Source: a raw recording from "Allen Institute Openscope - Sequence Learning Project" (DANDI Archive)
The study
Head-fixed mice passively watch three 2 s natural movie clips (A, B, C) while two-photon microscopy images four visual cortical areas at two depths each. Random-order sessions come before and after training on the fixed sequence A-B-C. The project asks whether cortical neurons come to predict a learned sequence, and whether this is common to several areas.

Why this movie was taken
It is one excerpt of many, not chosen for its content, from a random-order session with 3 earlier training sessions on record. Awake male mouse 680787 (Cux2-CreERT2;Camk2a-tTA;Ai93), lateromedial visual cortex (LM), 145 µm deep, 45 min into the session. GCaMP6f in upper-layer excitatory neurons brightens when a cell fires. Left: fluorescence. Right: same field as dF/F against each pixel's clip median, 0 to +26%, extra smoothing; flickering speckle is noise. 142 frames over 59.26 s (about 0.42 s apart, 4 raw frames averaged); 1.21 µm pixels; motion-corrected, no bleaching correction. Onsets (s): A -1.2, 12.8, 24.8, 32.8, 46.8, 48.8, 50.8, 56.8; B 10.8, 18.8, 30.8, 36.8, 44.8, 52.8, 54.8; C 0.8, 20.8, 22.8, 28.8, 34.8, 38.8, 42.8; grey 2.8-10.8, 14.8-18.8, 26.8, 40.8, 58.8. Mean running speed 0-1 cm/s.

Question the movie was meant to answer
Does fluorescence in this field change over the minute, where, and is any change related to the clips, grey screen or running?

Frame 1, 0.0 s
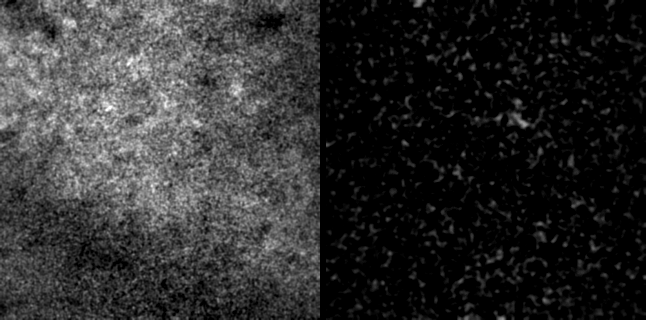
At 145 µm, this plane lies in upper layer 2/3 of LM, a higher visual area that receives much of its drive from primary visual cortex. Cux2-driven excitatory neurons carry GCaMP6f here. Spikes open voltage-gated calcium channels, and the calcium that enters brightens the sensor within tens to hundreds of milliseconds, then clears over roughly a second, so each averaged frame blurs individual spikes. Between the cell bodies lies neuropil, the mesh of labelled dendrites and axons, whose pooled calcium gives a diffuse glow. The experiment asks whether these cells merely respond to each clip or come to expect the A-B-C order; here the order is random, so an expectation learned in training could be violated.

Clip A has been on for just over a second and the mouse is nearly still. The population looks quiet: neuropil glow dominates, with a few compact bright spots that may be somata or processes, and dark gaps that are probably vessels. Lower fluorescence toward one edge could reflect sparser labelling or shadowing rather than less firing. In dF/F, only one small elongated cluster stands out from the speckle, possibly a weakly active cell or dendrite. One frame cannot tie it to clip A.

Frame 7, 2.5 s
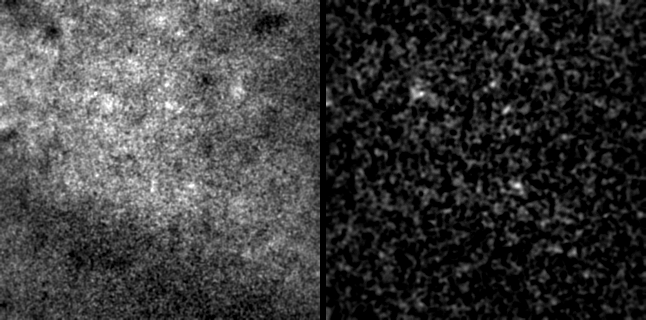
LM neurons fire sparsely and one after another as clip A gives way to clip C at 0.8 s, and then the diffuse glow of the whole network rises. A small spot in the dimmer tissue flares near the end of clip A and is gone by the next frame. About half a second into clip C, a compact, roughly soma-sized source lights up mid-field, just as another brightens at the field edge. The edge source lasts into the next frame, when a new source peaks about 17 µm from a faint one of the frame before, so probably a neighbouring cell rather than the same one growing. All have largely faded by 2.1 s, suggesting brief bursts. The cluster noted at 0.0 s also vanished within a frame, so it may have been noise.

At 2.5 s, 1.7 s into C, another mid-field source is lit, and dF/F is raised across nearly the whole field, suggesting pooled neuropil activity. Clip C drive is one explanation for that glow; arousal or a brightness shift are others. Only repeats of C can separate them.

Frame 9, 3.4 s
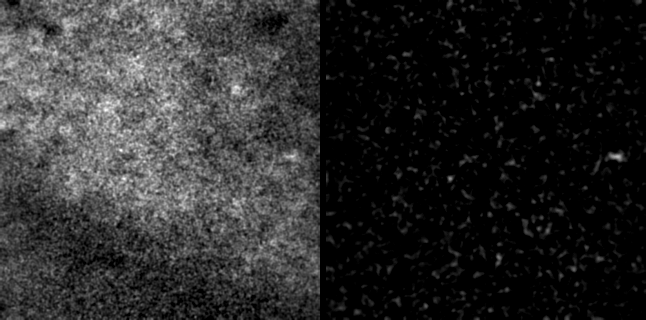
As clip C gives way to grey at 2.8 s, one neuron or dendrite fires strongly while the surrounding network falls quiet. The source, in dimmer tissue near the field edge, is not evident at 2.5 s, is the strongest signal in dF/F at 2.9 s, and is clearly weaker but still visible at 3.4 s. That quick rise and slower fall fit a short burst of spikes loading GCaMP6f with calcium that is then cleared. Its elongated shape suggests a dendrite, or a cell body with a process, in the plane. It could be responding to the end of C or to its last images; frame averaging blurs that order.

The small sources lit at 2.5 s have mostly faded by 2.9 s, and by 3.4 s dF/F has dropped across almost the whole field. Neuropil losing its visual drive would do this, but so abrupt and uniform a fall leaves arousal, focus or a brightness shift possible.

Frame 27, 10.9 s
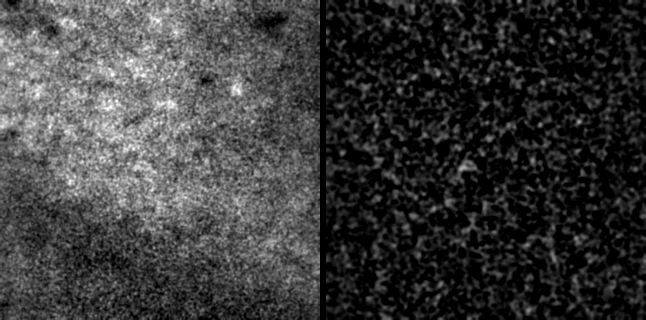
During eight seconds of grey screen, this patch of LM stays mostly quiet, with only isolated, brief activity. The edge dendrite or neuron active at 3.4 s is back to baseline by 4.6 s, when a roughly soma-sized source mid-field is weakly bright instead. The clearest event of the whole grey period comes at 6.3-6.7 s, when a compact source in the dimmer tissue fires for two frames and is gone by 7.1 s. Coming about 3.5 s after the last clip, it is probably spontaneous rather than a late response to C. At 10.9 s another source shows a faint crescent, perhaps part of a cytoplasmic rim, since GCaMP6f is largely excluded from the nucleus. Clip B began only 0.1 s earlier, so this is too early to call a B response.

The diffuse dF/F rises at 4.6 s, falls to its lowest near 6.7-7.1 s and is raised again at 10.9 s. Swings without a clip weaken C as the cause of the rise at 2.5 s.

The brighter spots and dark gaps keep the same contrast throughout, so the plane stays in place and these spots probably mark cells or processes with high resting fluorescence rather than sustained firing.

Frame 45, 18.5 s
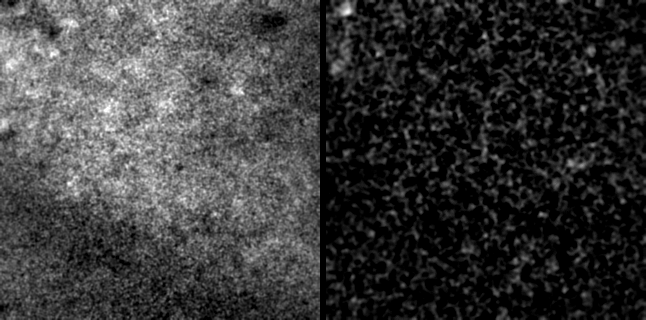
LM neurons fire in separate small groups as clips B and A play, then fall nearly silent in grey. At 12.2 s, late in B, two compact sources, probably somata or parts of them, are strong and a third is weak. Three other sources near the field edge are lit by 13.0 s, only 0.2 s into A, and by 13.4 s about six are active, several clear in raw fluorescence too. Sparse excitatory cells tuned to different image features would hand over like this, though the earliest may have started at the end of B. B followed by A also breaks the trained order, so one pass cannot separate response to A from response to the violation.

At 14.3 s, 1.5 s into A, the early group has faded and a compact source in the dimmer tissue fires strongly. It is the same site that flared 1.6 s into the previous A, at 0.4 s, a first hint that it prefers A's later images. The 10.9 s crescent did not persist into B.

Grey is not silent at first: a source near a dark gap fires at 15.1 s and is weakly lit again at 16.4 s. At 18.5 s a corner source fires and the glow partly recovers before the next clip, so some activity is probably spontaneous.

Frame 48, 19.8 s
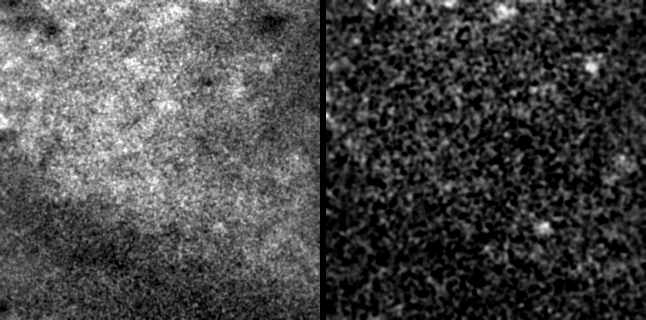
Clip B, starting at 18.8 s after grey, is accompanied by a new round of sparse firing in LM, with different sources taking turns. The corner source active at 18.5 s is gone by 18.9 s. A broad, soft patch, perhaps an out-of-focus cell or local neuropil, is already faint before B, clearest at 18.9 s and weaker at 19.3 s, so it probably began spontaneously.

Half a second into B, a compact source near the field edge fires strongly, and it shows in raw fluorescence too. It is the same site that fired at 2.9 s as C gave way to grey, so its firing is probably not tied to B. By 19.8 s only a weak, diffuse trace remains there, consistent with a short burst and calcium clearance. At least three other small sources are bright by then.

The diffuse glow at 19.8 s is the highest yet. The 18-21 s average is also the first to show any running, at 1 cm/s, so arousal that comes with movement is as likely a cause as visual drive, and similar swings occurred in grey. This pass therefore cannot separate a response to B from a change of state or a reaction to B appearing without A.

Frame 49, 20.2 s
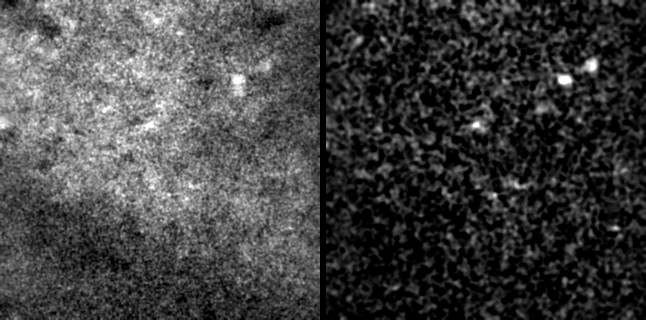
About 1.4 s into clip B, the active set in LM changes again, with one neuron joining a neighbour that is still active. The new source goes from no clear dF/F signal at 19.8 s to the strongest in the field, and stands out in raw fluorescence too. Such a jump within one averaged frame fits a burst of several spikes, probably in a soma. Its neighbour, already lit at 19.8 s, stays bright and may have strengthened, so it has probably kept firing or fired again, since calcium clearance alone should dim it.

A second compact source appears mid-field, also visible in the raw image, while two others active at 19.8 s, including the one lower in the field, have faded. A faint elongated signal may be a dendrite, but is close to noise.

The upper-field glow falls although B is still playing, so it does not simply follow clip presence. None of the sources that were strong at this phase of the first B, at 12.2 s, is active now. The handover therefore does not show that these cells prefer late-B images; spontaneous firing, or a change of state with the slight movement in these seconds, could select a different set.

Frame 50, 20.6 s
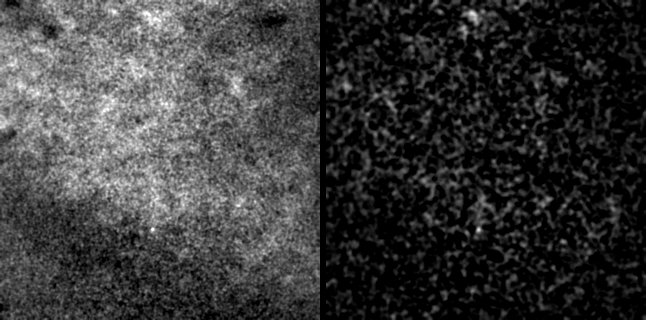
Near the end of clip B, the active group in LM drops out abruptly. The strong source, its neighbour and the mid-field source at 20.2 s all lose clear dF/F signal within one averaged frame, and only a faint, soft patch remains at the strong source in raw fluorescence. Firing that stopped during the previous frame, followed by calcium clearance, explains this: each of the two strongest keeps about a quarter of its peak, much like the source that peaked at 19.3 s, and GCaMP6f can fall by half in a few hundred milliseconds or less after a few spikes. The surrounding tissue is no sharper or softer than in other frames, so the cells have not left the plane, and several spikes remain the best reading of the 20.2 s flash.

A soft cluster at the upper edge is now raised in dF/F and raw fluorescence, probably a cell or local neuropil becoming active. A tiny spot lower down could be a process or noise. Clip C has not started, so neither change is a response to it; late-B drive, anticipation and spontaneous activity remain possible.

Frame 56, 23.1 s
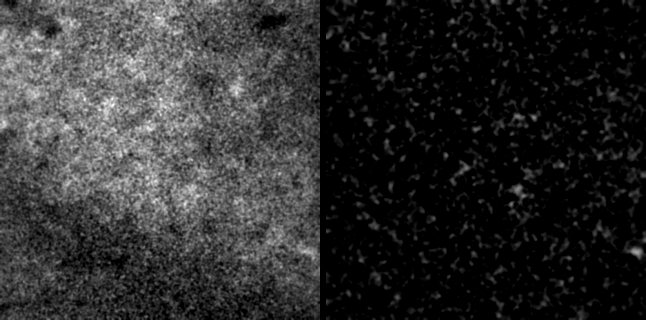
LM cells continue their sparse relay through clip C, which starts at 20.8 s. The soft upper-edge cluster fades by 21.0 s, while a diffuse mid-field patch brightens, too early in C to rule out leftover drive from B. A different upper-edge source flashes at 21.4 s. Another at the opposite side is faint at 21.9 s, strong at 22.3 s and not evident at 22.7 s. The edge source that fired early in the first C stays silent through this whole pass. Two mid-field sources then light up at 22.7 s, the stronger also visible in raw fluorescence; that one is the site lit at 2.5 s, and both times fall 1.7-1.9 s into C. By 23.1 s it is only a weak trace, consistent with a short burst followed by calcium clearance.

C restarts at 22.8 s, breaking the trained order. By 23.1 s the edge site of the first C begins to brighten again, yet diffuse dF/F has dropped across the field, so no population-wide surprise signal is evident. That drop, with C still showing, also weakens loss of visual drive as the explanation for the fall at 3.4 s; a network-state or brightness change remains possible.

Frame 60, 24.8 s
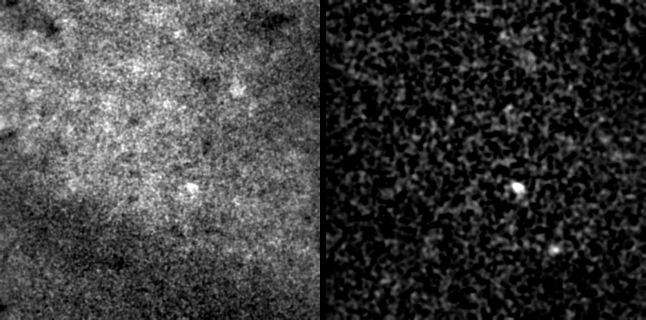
The second run of clip C brings out another relay in LM, and two sites now repeat their timing from earlier C passes. The mid-field source that fired near 22.7 s, and was only a trace at 23.1 s, is undetectable in between, then flares strongly at 24.8 s in both raw fluorescence and dF/F. With the 2.5 s flash this makes three firings of the same site near the end of C, as expected of a neuron preferring C's last images.

The edge source peaks at 23.5 s, 0.7 s into C, weakens at 24.0 s and is gone by 24.4 s, consistent with a burst followed by calcium clearance. It is the site that fired 0.5-0.9 s into the first C. It was silent in the C at 20.8 s, so its response is repeatable but not certain on every pass. An upper-edge source also flashes at 23.5 s, close in clip phase to the 21.4 s flash but about 18 µm away, so probably a different cell. Another fires nearby at 24.4 s.

A lower source joins at 24.8 s as diffuse dF/F rises. Clip A begins only then, too late to explain these changes; late-C drive, anticipation or a state change remains possible.

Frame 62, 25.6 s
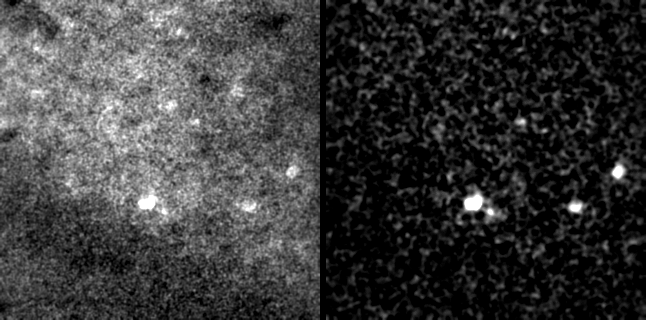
Clip A recruits an LM group led by one neuron with an unusually strong, sustained signal. About 0.4 s after A's onset at 24.8 s, a roughly soma-sized source with no clear dF/F before becomes the brightest in the field, and it stays bright at 25.6 s. Lasting two frames, and standing out in raw fluorescence too, it fits a burst of several spikes that probably continued or recurred. The mid-field source active late in C shrinks to a faint elongated patch at 25.2 s and is then gone, while the lower source vanishes within one frame.

By 25.6 s two more compact sources fire toward the field edge, and a small spot lights beside the leader, either a neighbour or one of its dendrites. These two sources and the small spot lie at the same places as members of the early-A group at 13.4 s, and two weaker ones at 25.2 s match sites lit at 13.0 s. The same ensemble has therefore returned at the same moment of A, once after B and once after C, so A's opening images are a better explanation than a broken sequence. Diffuse dF/F does not rise with the burst at 25.6 s, so this is firing by selected cells rather than a general surge.

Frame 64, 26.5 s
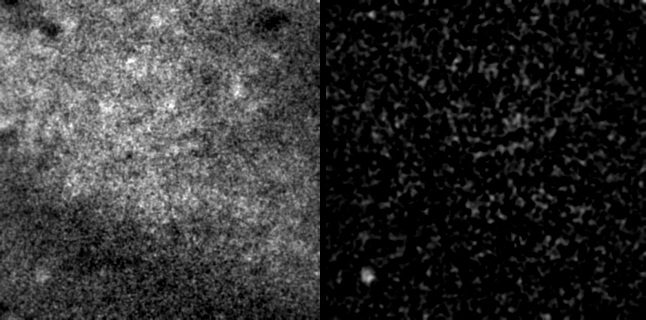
LM's early-A group goes quiet before clip A ends, so these neurons probably respond to A's opening images rather than to the clip as a whole. At 26.1 s, 1.3 s into A, the leader has dropped to a dim patch and its companion spot is lost. Of the two later sources, the outermost is gone and the other is a faint trace. A weak mid-field source persists, slightly broader. By 26.5 s none stands out. The leader's stepwise fall fits a burst ending and calcium being cleared. The outermost source falls faster, to about a fifth of its peak in one frame, which a single short burst can produce.

At 26.5 s a different, roughly soma-sized source lights in the dimmer tissue, faintly visible in raw fluorescence too. It is the same site that fired at 0.4 and 14.3 s, so it has now lit 1.5-1.7 s into all three A clips, strong evidence that it prefers A's later images. Diffuse dF/F falls while A still plays, again separating it from clip presence.

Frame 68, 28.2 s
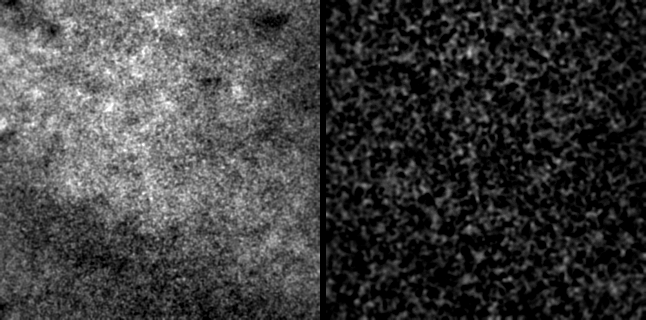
LM settles into sparse, nearly silent activity as clip A ends and grey begins at 26.8 s. The late-A source in the dimmer tissue is gone by 26.9 s, when one different compact source, probably a soma or part of one, fires in both raw fluorescence and dF/F. This frame falls only about 0.1 s into grey, so drive from A's last images is more likely than a response to its disappearance, though spontaneous firing is possible. It is undetectable by 27.3 s, consistent with a short burst.

No comparably strong source follows. Instead, diffuse dF/F starts to rise at 27.7 s and is higher across most of the field by 28.2 s, before clip C. This second clear rise in grey again argues against clip drive. The tissue keeps the same fine structure while it brightens, so a focus shift is unlikely. Grey periods vary in length, so precise anticipation of C is also unlikely. Running averages 1 cm/s over both 24-27 s and 27-30 s, as it did around the high glow at 19.8 s, so an arousal-linked change in neuropil activity or blood flow is a reasonable guess.

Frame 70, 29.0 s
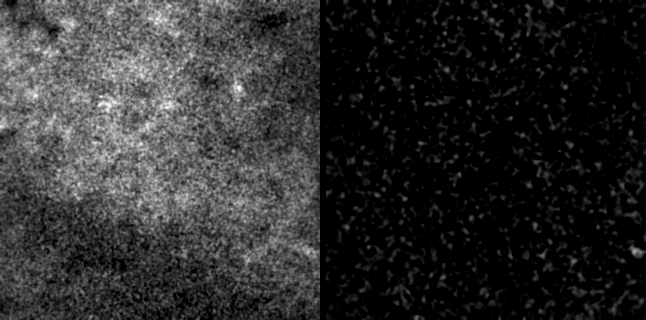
LM's diffuse signal collapses before clip C arrives, so the rise seen at 28.2 s was a passing fluctuation rather than a build-up toward the clip. Field-wide dF/F is already lower at 28.6 s, still in grey, and falls further by 29.0 s, 0.2 s after C's onset at 28.8 s. A shared change in neuropil activity, perhaps linked to arousal, could do this. Dark gaps and fine structure keep their usual contrast at 29.0 s, so the plane has probably not moved in depth.

Against that quiet background, one compact source at the field edge brightens at 29.0 s in dF/F, and raw fluorescence shows it at the end of a thin, curved structure, possibly a dendrite. It is the same edge site that fired early in the C clips at 0.8 and 22.8 s, though not in the one at 20.8 s. A response to C's first images is therefore likely, and this time it follows grey. No broader group has yet joined it.

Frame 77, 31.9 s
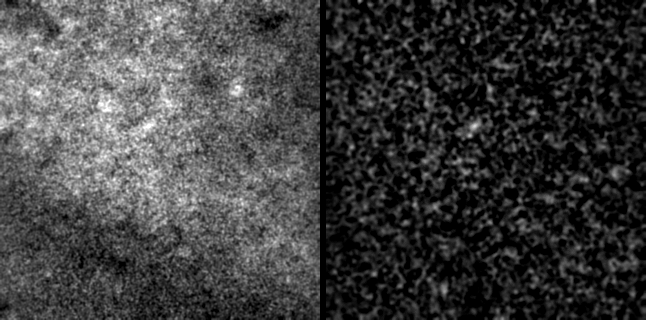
An LM neuron or dendrite at the field edge fires strongly early in clip C, then a different, sparser relay accompanies clip B. The source just emerging at 29.0 s is intense at 29.4 s, weaker at 29.8 s and essentially gone by 30.3 s, in raw fluorescence as well as dF/F. That course fits a spike burst followed by calcium clearance. The same site had this timing in the C clips at 0.8 and 22.8 s, so it probably prefers C's early images. At 30.7 s, 1.9 s into C, two other mid-field sources flash, one of them the site that fired late in C at 2.5, 22.7 and 24.8 s. Early-C and late-C cells thus take their usual turns within one clip.

B begins at 30.8 s. A compact source, probably a soma, fires by 31.1 s, another elsewhere appears weakly at 31.5 s, and a small elongated mid-field source follows at 31.9 s, each a one-frame event so far. No strong edge flash like the one half a second into the 18.8 s B recurs, so that was probably spontaneous. Diffuse dF/F rises at 31.5 and 31.9 s, as it did about 1 s into that earlier B, but similar swings in grey leave a state change possible.

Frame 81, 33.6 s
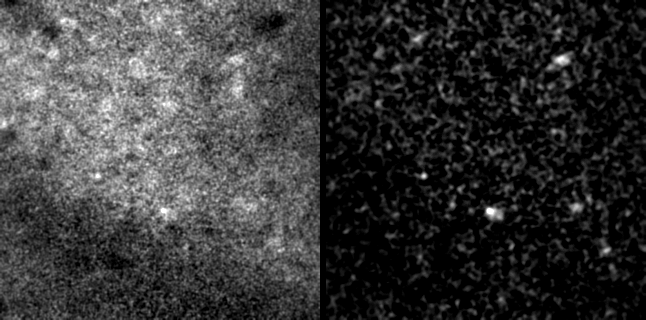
LM hands activity from a few strongly firing late-B cells to a scattered group early in clip A. At 32.4 s, 1.6 s into B, a compact, probably somatic source fires intensely in both raw fluorescence and dF/F. It is smaller but still bright at 32.8 s and gone by 33.2 s, as expected of a spike burst followed by calcium clearance. This site was the weak third source at 12.2 s in the first B; the strong source 1.4 s into the 18.8 s B was elsewhere, and this site was silent then. An edge source flares just as A begins at 32.8 s, too early for an A response, then fades.

By 33.2 s, a mid-field and an upper source fire; by 33.6 s, the first is gone, the second is a trace, and about five others are active. Three of them, including the small spot beside the 25.6 s leader, are sites of the early-A group at 13.4 s, while the leader itself and the outermost source are silent. This is the third such group 0.6-0.8 s into A, after B twice and C once, so early-A drive explains it better than surprise at one particular transition. The partial membership shows that each cell's response varies from pass to pass.

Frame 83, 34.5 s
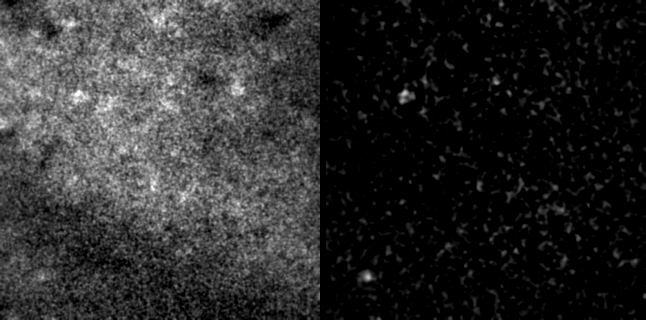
LM's early-A group falls silent before clip A ends, and a smaller late-A set replaces it, as in the previous A. By 34.0 s, 1.2 s into A, only a faint elongated trace of an upper source remains, consistent with brief bursts followed by calcium clearance and with cells that prefer A's opening images.

In the dimmer tissue, a weak, diffuse patch appears at 34.0 s and becomes a compact, roughly soma-sized source by 34.5 s, faintly visible in raw fluorescence too. It is the same site that fired at 0.4, 14.3 and 26.5 s, so it has now lit 1.5-1.7 s into all four A clips, two of them after B and one after C. A cell that prefers A's later images explains this better than chance or sequence violation. A second source lights in the brighter tissue at 34.5 s.

Diffuse dF/F falls again while A plays, with the tissue's fine structure unchanged, so this is more likely a change in neuropil activity or overall brightness than in depth.

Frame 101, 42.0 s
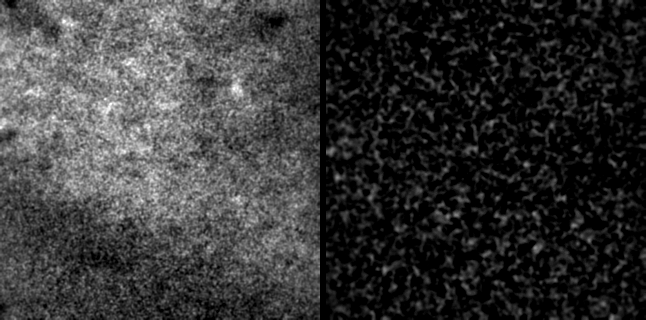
An LM neuron or dendrite at the field edge repeats again with clip C. It is bright 0.5-0.9 s into the C that follows A at 34.8 s, undetectable during B, and bright again, less strongly, 0.7 s into the C at 38.8 s. It has now fired in five of six C clips, after A, B, C and grey, so early-C tuning explains it and sequence violation is not needed.

Other cells take turns. Two more strong sources accompany the first C, and a small one fires late in it at 36.6 s. Weaker patches appear as B begins, and two compact sources, probably somatic, fire 1.4 s into B. Both were active late in the first B, and the stronger was the intense one at 32.4 s. A source at the opposite edge follows at 38.7 s, as it did at the end of the previous B. As C gives way to grey at 40.8 s, two sources are intense, one of them the site of 36.6 s, probably driven by C's last images. The late-C cell of 22.7 and 24.8 s is silent, so the cells answering one moment of C vary.

By 42.0 s, no compact source is active, while diffuse dF/F is raised in grey, again separating it from clip drive.

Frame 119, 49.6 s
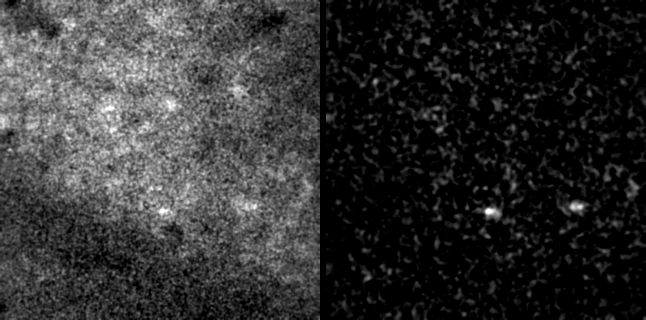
LM repeats its clip-linked turn-taking cell by cell. The edge neuron or dendrite fires intensely 0.5 s into clip C, which starts at 42.8 s after grey, joined at 43.7 s by a source that also fired 0.9 s into the C at 34.8 s. By 44.6 s, late in C, it is silent, and two strong sources take over, one of them the late-C site of 40.8 s. B then brings little until 46.2 s, 1.4 s in, when the late-B cell of 32.4 and 38.2 s fires again, followed at 46.7 s by the edge source that marks the end of B.

Early in A, at 47.5 s, two strong sources fire, both members of the early-A group of 13.4 and 33.6 s. At 48.3 s, 1.5 s into A, the late-A cell in the dimmer tissue fires very strongly, with two others elsewhere. It has done so late in all five A clips so far, and this is its largest response yet. Diffuse dF/F is low then.

A immediately repeats. A mid-field source flashes at 49.2 s, and at 49.6 s, 0.8 s in, two sites of the early-A group are active again, plus a faint edge patch. The group looks smaller than at 13.4 s; adaptation to the repeat or ordinary variability could explain that.

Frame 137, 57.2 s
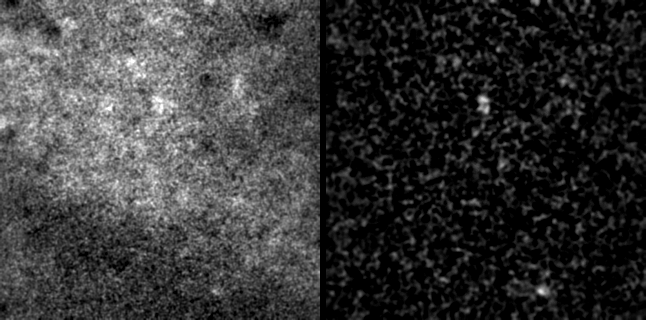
LM repeats its phase-linked firing through the end of the second A, then A, B, B and A. The late-A cell in the dimmer tissue fires strongly at 50.4 s, leaves a trace 0.1 s into the third A, and returns at 52.1 s to a full peak at 52.5 s, 1.7 s in. Its late response thus does not adapt over three A clips in a row. The early-A group behaves differently: it is silent at 51.3 and 51.7 s in the third A, after firing in the first two, as cells that adapt to a repeat would, although diffuse signal is also lowest then.

B is silent at 53.4 s, 0.6 s in, but at 54.2 s the late-B pair of 38.2 s fires strongly, and by 54.6 s the edge source that marks the end of B follows with two others. In the repeated B a source fires at 55.1 s that also fired 0.3 s into the B at 30.8 s. The late-B pair is active again by 56.3 s. The repeat breaks the trained order, yet no field-wide surge is evident.

At 57.2 s, 0.4 s into A, a mid-field source and a dimmer-tissue source are active. The latter lies far from the late-A cell, so it is a different neuron and does not weaken that cell's tuning.

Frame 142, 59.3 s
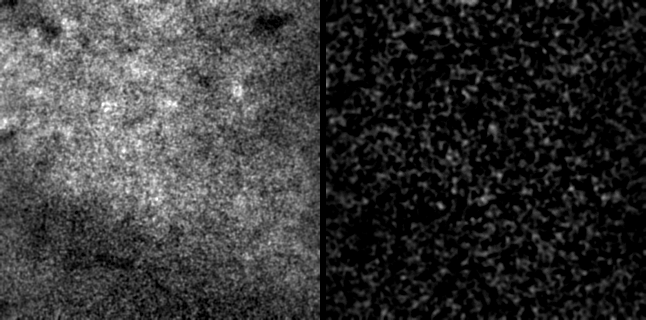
LM runs through a full relay during the last clip A, then falls nearly silent in grey. By 57.6 s the mid-field source is gone, the early dimmer-tissue neuron is brighter, and a soft patch joins it at a site of the early-A group. At 58.0 s, 1.2 s into A, two compact sources near the field edge fire intensely. Both also fired 1.1 s into the A at 46.8 s. By 58.4 s each has fallen to about a quarter of its peak, a usual loss for one averaged frame here, so short bursts explain it.

At 58.4 s, 1.6 s into A, the late-A cell in the dimmer tissue becomes the strongest source, with a weaker one mid-field. It has now fired late in all eight A clips. It leaves a trace at 58.8 s, as grey begins, and almost none at 59.3 s. An upper-edge source brightens at 58.8 s and fades.

Over the minute, fluorescence changes mainly as brief bursts at scattered cells, many locked to particular moments of a clip, best shown by the late-A, early-C and late-B sites. Diffuse swings do not follow clips or grey closely, and the little running recorded is too slight to test properly.

